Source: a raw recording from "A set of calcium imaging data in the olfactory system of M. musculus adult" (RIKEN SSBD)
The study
In vivo two-photon GCaMP imaging of the adult mouse olfactory system (sensory neuron cell bodies, their axon terminals in glomeruli, and mitral/tufted cells), comparing activity during nasal airflow and during odors at several dilutions.

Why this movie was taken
It is one recording of many in that collection, not chosen for its content. A living, tracheotomized mouse expresses GCaMP3 in mitral/tufted cells (dendrites in glomeruli, inferred). Odor: valeraldehyde 1:100 (dilution inferred from the file name); artificial sniffing, one cycle per 0.6 s (inferred). Both panels show the same 509 x 509 µm field, 1.99 µm per pixel. Left: fluorescence in gray. Right: dF/F against the mean of 48-53 s; black no change, red +30%, yellow +80%, white +150% or more, blue -25%, cyan -50%. There are 88 frames, 0.429 s apart, from 39.9 to 77.3 s of an 81 s recording. Odor times are not recorded; onset near 55 s is only inferred from signal timing in sampled trials of the series, and the offset is unknown. Frames are a 3-frame running mean and the right panel is blurred by 4 µm; there is no motion or bleaching correction, and detector offset is not subtracted. Single sniffs cannot be resolved; fast flicker or banding may be aliasing.

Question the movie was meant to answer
Does mitral/tufted cell fluorescence change around the time of the odor and, if so, where, when, in which direction and for how long?

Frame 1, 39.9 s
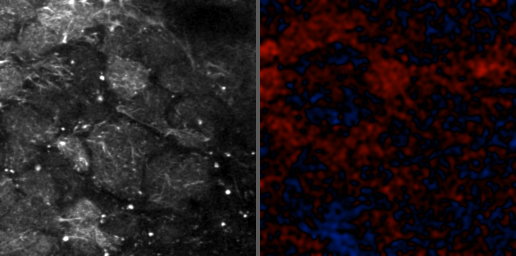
The mitral and tufted cells, the output neurons of the olfactory bulb, are in their pre-odor state, with modest, uneven activity across glomeruli. Their GCaMP3-filled dendritic tufts form the rounded, textured territories, many roughly 80-130 µm across, separated by darker borders where interneurons and glia probably lie; the fine bright strands are probably dendrites.

From other work, each glomerulus collects axons of sensory neurons expressing one odorant receptor. Their glutamate excites the tufts, and calcium entry brightens GCaMP3, while local interneurons can restrain both the axon terminals and the tufts. Airflow alone can also drive sensory axons, in about half of all glomeruli (reviewed in PMC13116878), so artificial sniffing may sustain activity without odor. The experiment asks which glomeruli valeraldehyde excites or suppresses on top of that.

Now, well before the inferred onset, the bright textured glomerulus in the close-up sits about 10% above its later 48-53 s reference, and several neighbors sit above theirs more weakly, while the bright glomerulus with a straight horizontal process and a dim area near the textured one sit a few percent below. These differences are partly grainy, but their match to some whole glomeruli suggests variable spontaneous or airflow-driven input; one time point cannot tell flicker from slow drift, and a small focal shift could contribute. They are not odor responses.

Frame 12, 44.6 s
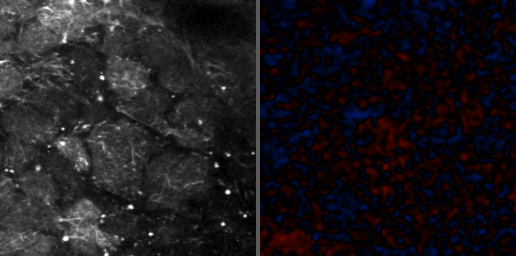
The mitral and tufted cells remain in a fluctuating pre-odor state, with no glomerulus building a sustained response. The bright textured glomerulus and its neighbors lost their mild elevation within about a second, and the straight-process glomerulus, which had been below reference, rose slightly above it over the same step. Much of the field then dipped weakly by 43.8 s and was back near reference at 44.6 s. That speed and the opposite signs argue against slow drift, and against bleaching as the main cause.

Brief shifts in airflow-driven or spontaneous input, shared among glomeruli through local circuits, could produce this, but so could small tissue movements or aliased sniffing. A dim zone below the bright textured glomerulus stays slightly low from about 42 s, where faint baseline fluorescence exaggerates small changes. The tufts' unchanged gray pattern suggests a stable imaging plane, so these fluctuations set the background that a valeraldehyde response must exceed.

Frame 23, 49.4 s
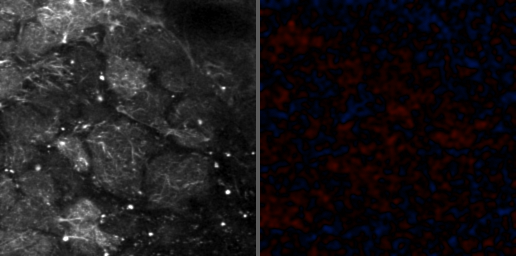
The mitral and tufted cells are still in their pre-odor state, and no glomerulus holds a change. Tufts in the near, larger glomerulus of the central pair rose weakly at 46.3-46.8 s, roughly filling its outline, then returned near reference by 47.6 s. A neighboring glomerulus dipped at 48.5 s, then sat near or slightly above reference at 49.4 s, when weak elevation was scattered across several territories.

Because some of these swings fit single glomeruli, they probably include real changes in shared spontaneous or airflow-driven input, or in local inhibition, rather than only whole-field brightness shifts. They are no larger than the frame-to-frame flicker, however, and the running mean makes adjacent frames share data, so aliased sniffing or slight tissue movement remains possible. The dim zone below the bright textured glomerulus lost its deficit by 46.3 s and only partly regained it, so it was fluctuating too, not steadily suppressed. The current frame lies inside the reference window, so near-zero differences are partly expected.

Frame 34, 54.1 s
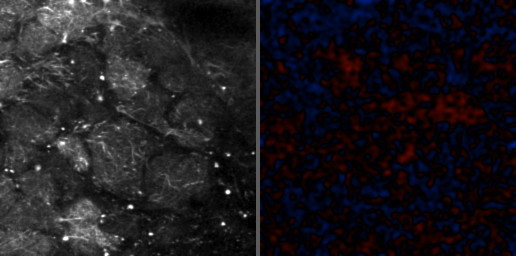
The mitral and tufted cells show no clear valeraldehyde response yet. Tufts in two adjoining glomeruli, right of the bright textured one and above the large central pair, are raised by only about 5% at 54.1 s, and a dim territory on the bright textured glomerulus's other side by about 7%. Both rises were already present at 53.7 s, and the first runs as a band across a glomerular border, along the scan direction, as aliased sniffing or a brief movement would leave it. I would not call it odor-driven: it is flicker-sized and precedes the inferred onset, though that time is uncertain. Whether it persists will be the test.

Earlier swings were equally brief. The bright textured glomerulus dipped across much of its area at 53.2 s and recovered by 54.1 s, perhaps through briefly weaker airflow-driven input or stronger local inhibition. A small dim zone above the large central glomerulus went from below reference at 50.2 s to about 9% above it at 51.9 s and was near it by 52.4 s, its low baseline exaggerating the change. At 51.9 s much of the lower field dipped while the upper field did not, as sniffing aliased against the line scan could produce.

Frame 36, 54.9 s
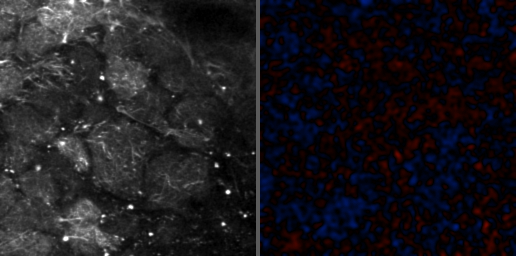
The mitral and tufted cells still show no sustained valeraldehyde response, and the rise in the two adjoining glomeruli did not persist. It was weaker but clear at 54.5 s, mainly in one part of the band, and had faded to a faint scatter by 54.9 s. Because each image averages three frames, one brief fluctuation around 54.1 s could account for most of this, which favors passing input, movement or aliased sniffing over odor drive.

Tufts in the territory beside the compact glomerulus, on the side away from the large central pair, went from slightly above reference to slightly below. The bright glomerulus with the straight horizontal process then dipped, most clearly at 54.9 s. Its high baseline makes exaggeration of a faint signal less likely, so calcium there may be falling through weaker airflow-driven excitation or stronger local inhibition. The dip is still flicker-sized, so suppression by odor would require it to last or deepen.

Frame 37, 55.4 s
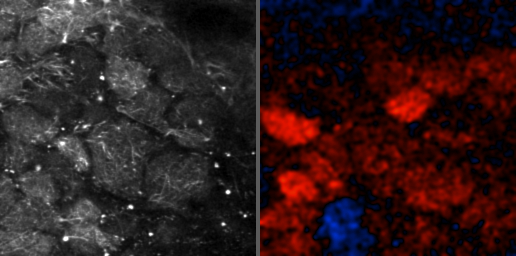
The mitral and tufted cells now begin a glomerulus-specific response, very probably to valeraldehyde. Tufts in three separate glomeruli brighten together by roughly 25-30%: one up and to the side of the compact glomerulus, one below it on that same side, and the round one just below the bright textured glomerulus. The rises fill whole glomeruli and stand out in the gray view, as expected if odor-activated sensory axons release glutamate onto shared tufts. The running mean probably dilutes this first step, so calcium may have risen faster and higher.

The far member of the large central pair and much of the lower field rise more weakly, through weaker input or out-of-focus neurites. The upper field is not yet raised, but its lines may have been scanned before the odor took effect. Better evidence against a general brightness change is that the changes have opposite signs in neighboring glomeruli.

The straight-process glomerulus dips to about 10% below reference as its neighbors rise, meeting my test for deepening. Interneuron inhibition or reduced sensory drive could lower its calcium; persistence is still untested.

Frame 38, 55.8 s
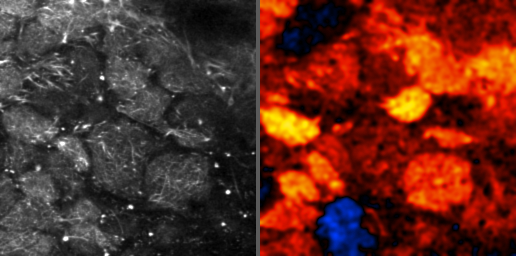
The mitral and tufted cells now respond strongly across many glomeruli, supporting a valeraldehyde response. Tufts in the first three glomeruli climb further, two of them to roughly 70-80% above reference, so calcium is still accumulating under probable sensory drive. An elongated glomerulus overlapping the edge of the compact one, the far member of the large central pair, the narrow territory above it and territories beside the bright textured glomerulus now join at about 35-50%. The odor probably also activates less sensitive receptors there, or lateral excitation helps. The compact glomerulus itself rises less, to about 25%.

The upper field has now risen too, as expected if its lines were simply read before the odor took effect one frame earlier. The response is selective all the same: the bright textured glomerulus and the near central one change little, while a dim territory between responders stays near reference.

The straight-process glomerulus falls further, from about 10% to 15% down, its whole outline now sharper. This favors glomerulus-specific suppression, through interneuron inhibition or reduced sensory input, though the running mean links these frames.

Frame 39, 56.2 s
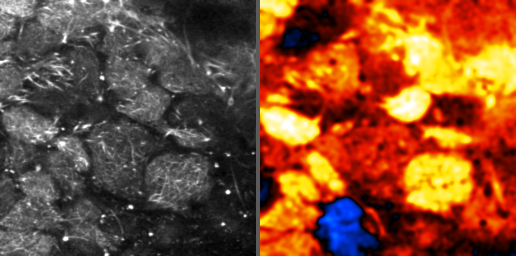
The mitral and tufted cells are still gaining calcium in a widespread, glomerulus-specific valeraldehyde response. Tufts in the round glomerulus just below the bright textured one, and those up and to the side of the compact one, now exceed 130% above reference. The territories beside the bright textured glomerulus have nearly caught up, while the elongated glomerulus, the far central one and the narrow territory above it reach roughly 80-90%, twice the compact glomerulus's 40%. These differences probably reflect receptor affinity and sensory input, with GCaMP3 summing calcium over successive sniffs.

The bright textured and near central glomeruli rise only about 20-30%, perhaps partly through out-of-focus neurites. The dim territory between responders still barely changes, although a small spot in it, probably a crossing dendrite, brightens.

The straight-process glomerulus deepens to slightly more than 20% below reference. Its dip has now outlasted the running mean's overlap, and a curved neurite beside it rises, which further supports local suppression. A weak dip near the upper edge is instead shrinking, perhaps as excitation overtakes inhibition.

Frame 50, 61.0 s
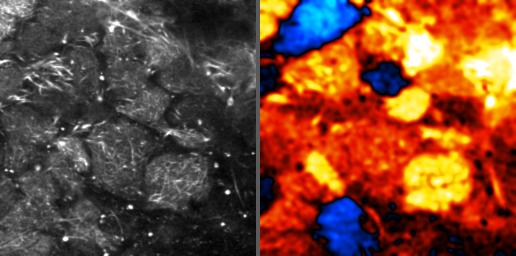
The mitral and tufted cells now split into sustained, transient and suppressed glomerular responses, rather than all staying at the initial peak. Most responders peak around 57 s. Tufts in the glomerulus up and to the side of the compact one exceed 140% above reference at 57.1 s, then fall, fastest after 58 s, to roughly 30%. The round glomerulus just below the bright textured one, an equally early and strong responder, still holds about 100%, the far central one about 80%, and the strongest upper responders more than 100%, so a common odor offset is an unlikely explanation. Adaptation of particular receptors, or inhibition of axon terminals and tufts, probably ends some responses early.

Suppression also spreads. The upper-edge glomerulus, slightly above reference at 56.7 s, falls steadily to about 45% below it. The bright textured glomerulus goes from about 25% above reference at 56.7 s to slightly below by 61.0 s. The straight-process glomerulus stays down slightly more than 20%. These different delays probably reflect gradually recruited interneuron inhibition, withdrawal of sensory drive, or calcium decaying as that drive falls; neighbors staying bright argues against bleaching.

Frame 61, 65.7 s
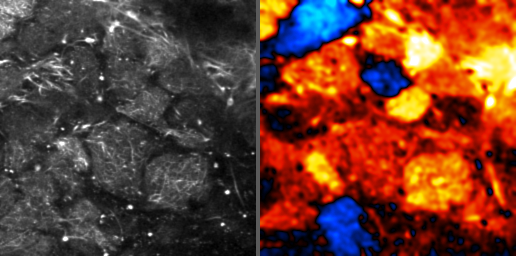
The mitral and tufted cells keep diverging: some excitatory responses decline while others outlast them. Tufts in the far central glomerulus slide from about 80% above reference at 61.4 s to roughly 50-60% by 64.8 s and level off; the narrow territory above fades to roughly 35%. Yet the round glomerulus below the bright textured one and the elongated one lose little, and the strongest upper responders stay near or above 100%. Receptor-specific adaptation or local inhibition probably contributes; odor offset with unequal clearance or persistent firing is possible.

The glomerulus up and to the side of the compact one, first among the strongest responders, completes its fall from about 30% above reference to around or slightly below it by 64.0 s, and stays there. Loss of its sensory drive would be enough to explain that. The bright textured glomerulus deepens modestly to about 13% down, while the upper-edge and straight-process glomeruli remain suppressed, consistent with sustained inhibition or reduced sensory input.

Beside the upper-edge glomerulus, a small neurite or cell body brightens progressively as its neighbor stays suppressed. It could be an active inhibitory partner, but GCaMP3 labeling favors a mitral/tufted process serving another glomerulus.

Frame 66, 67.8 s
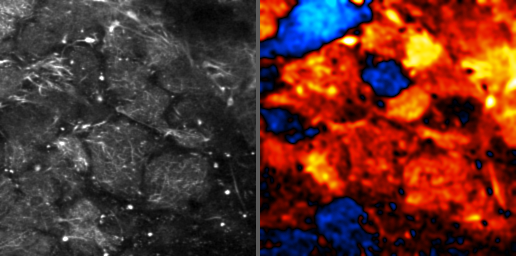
The mitral and tufted cells hold most of their valeraldehyde responses for about 1.5 s, then several excitatory responses drop together. Tufts in the far central glomerulus stay near 50-60% above reference until 67.4 s and reach roughly 30-35% at 67.8 s. The round and elongated responders, the corner glomerulus and the strongest upper responders decline at the same step, the last to around 65-85%. This synchrony, unlike the earlier staggered declines, suggests a shared loss of sensory drive, possibly odor offset, with GCaMP3 lagging as calcium clears. A broad inhibitory swing or aliased sniffing could also do this, so it must persist.

The straight-process glomerulus recovers from about 20% to 11% below reference as the others fall, which argues against uniform dimming and fits inhibition easing or airflow drive returning, but the upper-edge glomerulus does not recover.

Separately, the glomerulus up and to the side of the compact one settles about 10% below reference from 66.6 s, having passed from strong excitation into a deficit, while a lower peripheral territory fades gradually, so local suppression or withdrawal of excitation was already continuing before the shared drop.

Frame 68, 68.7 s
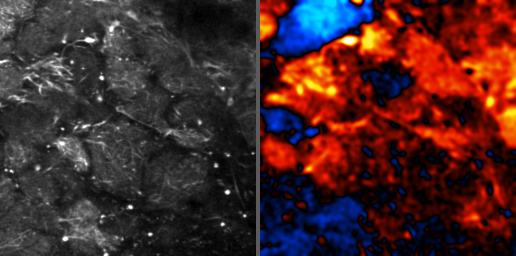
The mitral and tufted cells are losing much of their odor-driven excitation. The shared drop has deepened over two frames, which makes odor offset, or another broad loss of sensory drive, more likely. Tufts in the far central glomerulus fall from about 30-35% above reference to near it, most of this by 68.3 s. The strongest upper responder falls from about 85% to 30%, and the round one to roughly 20%. This speed suggests calcium is being cleared once glutamate input drops.

The loss is unequal: the narrow territory above the far central glomerulus stays near 35-40%, perhaps through continuing input or firing. A small territory between the upper-edge and bright textured glomeruli instead rises from about 55% to 80%.

The bright textured glomerulus, about 14% down at 67.8 s, recovers nearly to reference, mainly after 68.3 s, so its probable inhibition eases, or its airflow drive returns, just behind the excitation. The straight-process glomerulus holds the partial recovery it made at 67.8 s, near 10% down. The upper-edge glomerulus stays near -45%, suggesting separate control. Some lower peripheral territories sink below reference, perhaps through lingering inhibition or weaker baseline drive.

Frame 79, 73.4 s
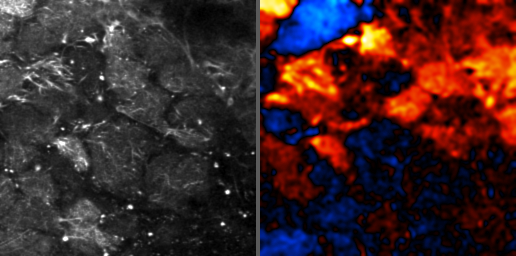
The mitral and tufted cells now show a late phase, in which some glomeruli gain calcium again after the shared drop. Tufts in the round glomerulus below the bright textured one, an early responder that had held about 80% until that drop, climb from about 20% above reference at 69.1 s to 60-65% at 70.4-71.7 s, then ease to about 40%. The corner glomerulus beyond the upper-edge one climbs from about 20% to roughly 100%, and the small territory between the upper-edge and bright textured glomeruli keeps rising to about 100%; both remain near 90%. The adjoining upper glomerulus rises and fades more weakly. Such sharply bounded rises suggest an off-response: release from inhibition, rebound firing or delayed sensory input. Since odor offset is unrecorded, renewed drive cannot be excluded.

The near central glomerulus instead settles a few percent below reference from about 70.5 s, perhaps through lingering inhibition or weaker airflow drive. The compact glomerulus holds near 30% while the elongated one overlapping its edge has returned to reference, so they are probably separate glomeruli; prolonged firing or slow calcium clearance outlasts the main response in one only. The upper-edge glomerulus recovers only slightly, still about 35% down.

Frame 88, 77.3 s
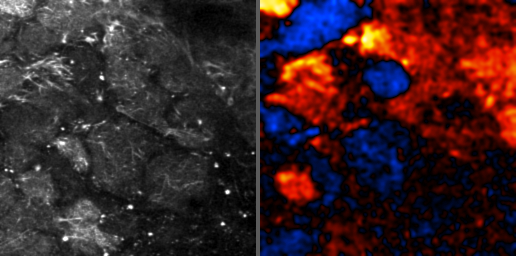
The mitral and tufted cells have not returned to baseline by the end of the movie; individual glomeruli still gain or lose calcium at their own pace. Tufts of the bright textured glomerulus, near reference at about 70-73 s, sink again, slowly to about 8% down by 76 s and to about 15% in the last frame. This is a second dip in a glomerulus already suppressed by nearly 20% during the odor response, and its last step is too recent to count as lasting. Airflow-driven input or local inhibition may be varying there; neighbors staying raised argues against bleaching or a focal shift.

The two round off-response glomeruli beside it fade to about 15-20%, and the compact glomerulus falls below 10%, so their late calcium was prolonged but not permanent. Yet the glomerulus below the compact one, an early responder that had fallen to reference, climbs from about 10% to 25% by 74.7 s and holds, perhaps through rebound or renewed sensory drive.

The straight-process glomerulus reaches reference or slightly above, whereas the upper-edge one recovers from about 35% to 20-25% below it, so suppression lifts on very different schedules.

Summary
Mitral and tufted cells receive glutamate from sensory axons in glomeruli, each serving one odorant receptor in other work; interneurons restrain both partners. GCaMP3 reports calcium in the tufts. Until about 55 s, activity fluctuated briefly, probably with airflow or spontaneous input, movement or aliased sniffing. At 55.4 s several whole glomeruli brightened, and by 57 s many stood 70-150% above reference. The straight-process glomerulus fell slightly more than 20%.

Responses then diverged. One of the strongest responders, up and to the side of the compact glomerulus, faded to reference by 63-64 s and then below it, while the round glomerulus below the bright textured one held about 80%. The upper-edge glomerulus sank to about 45% below reference, and the bright textured one to nearly 20%. A shared drop at 67.8-68.7 s suggests odor offset. At 70-72 s some glomeruli brightened again. The straight-process glomerulus recovered by the end; the upper-edge one remained 20-25% down, and the bright textured one, back near reference at 70-73 s, dipped again.

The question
Fluorescence clearly changes from 55.4 s, in both directions and glomerulus by glomerulus. The 54.1 s frame shows only weak, brief variation of about 5%, whereas 56.2 s shows widespread excitation beside sharply bounded suppression. The 67.8 s frame shows reduced excitation and wider suppression, and 77.3 s shows incomplete recovery. Excitation lasted from about 5 s to more than 12 s; some suppression lasted about 20 s, to the end.

Two other valeraldehyde trials of the same field repeat the onset, the pattern, the shared drop and the late rises within about a frame, while the fluctuations before 55 s hardly repeat. The response is therefore locked to the trial's events, not chance. Unrecorded odor times and the lack of an odor-free airflow control leave the link to valeraldehyde probable, not proven. Latencies below about one second are blurred by averaging and scan timing. The gray pattern shifted by less than 1 µm, too little to explain whole glomeruli changing, but percentages depend on the unsubtracted detector offset.

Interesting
1. The strongly suppressed glomeruli were among the brightest before odor: the straight-process, upper-edge and bright textured ones. At 64-66 s most of the brightest twentieth of the field was below reference and almost none of the dimmest half. They may carry high airflow-driven activity that the odor removes. In other work, suppressed tufts usually lost glutamate input in awake mice, less consistently under anesthesia (PMC8059884), so less sensory drive is as plausible as recruited inhibition. Confidence is moderate: the bright corner glomerulus was excited, and decreases are harder to detect in dim tissue. Stopping airflow before odor would test this.

2. The glomerulus up and to the side of the compact one exceeded 130% at 56.2 s but lay 10-20% below reference at 67.8 and 77.3 s, while others stayed raised. The two other trials show the same reversal, sooner. Adapting sensory input, or delayed inhibition overtaking excitation, could cause it. I am sure of the reversal, not of its cause. Imaging sensory terminals and tufts together, with GABA receptors blocked locally, would separate input loss from inhibition.

3. Some glomeruli brightened again after the shared drop: the round one to about 65%, the corner one to about 100%. This may be an off-response or rebound. Confidence is high for the rise, which recurs in the other trials, and low for its mechanism. Recorded valve times and varied odor durations would test whether it follows odor offset.

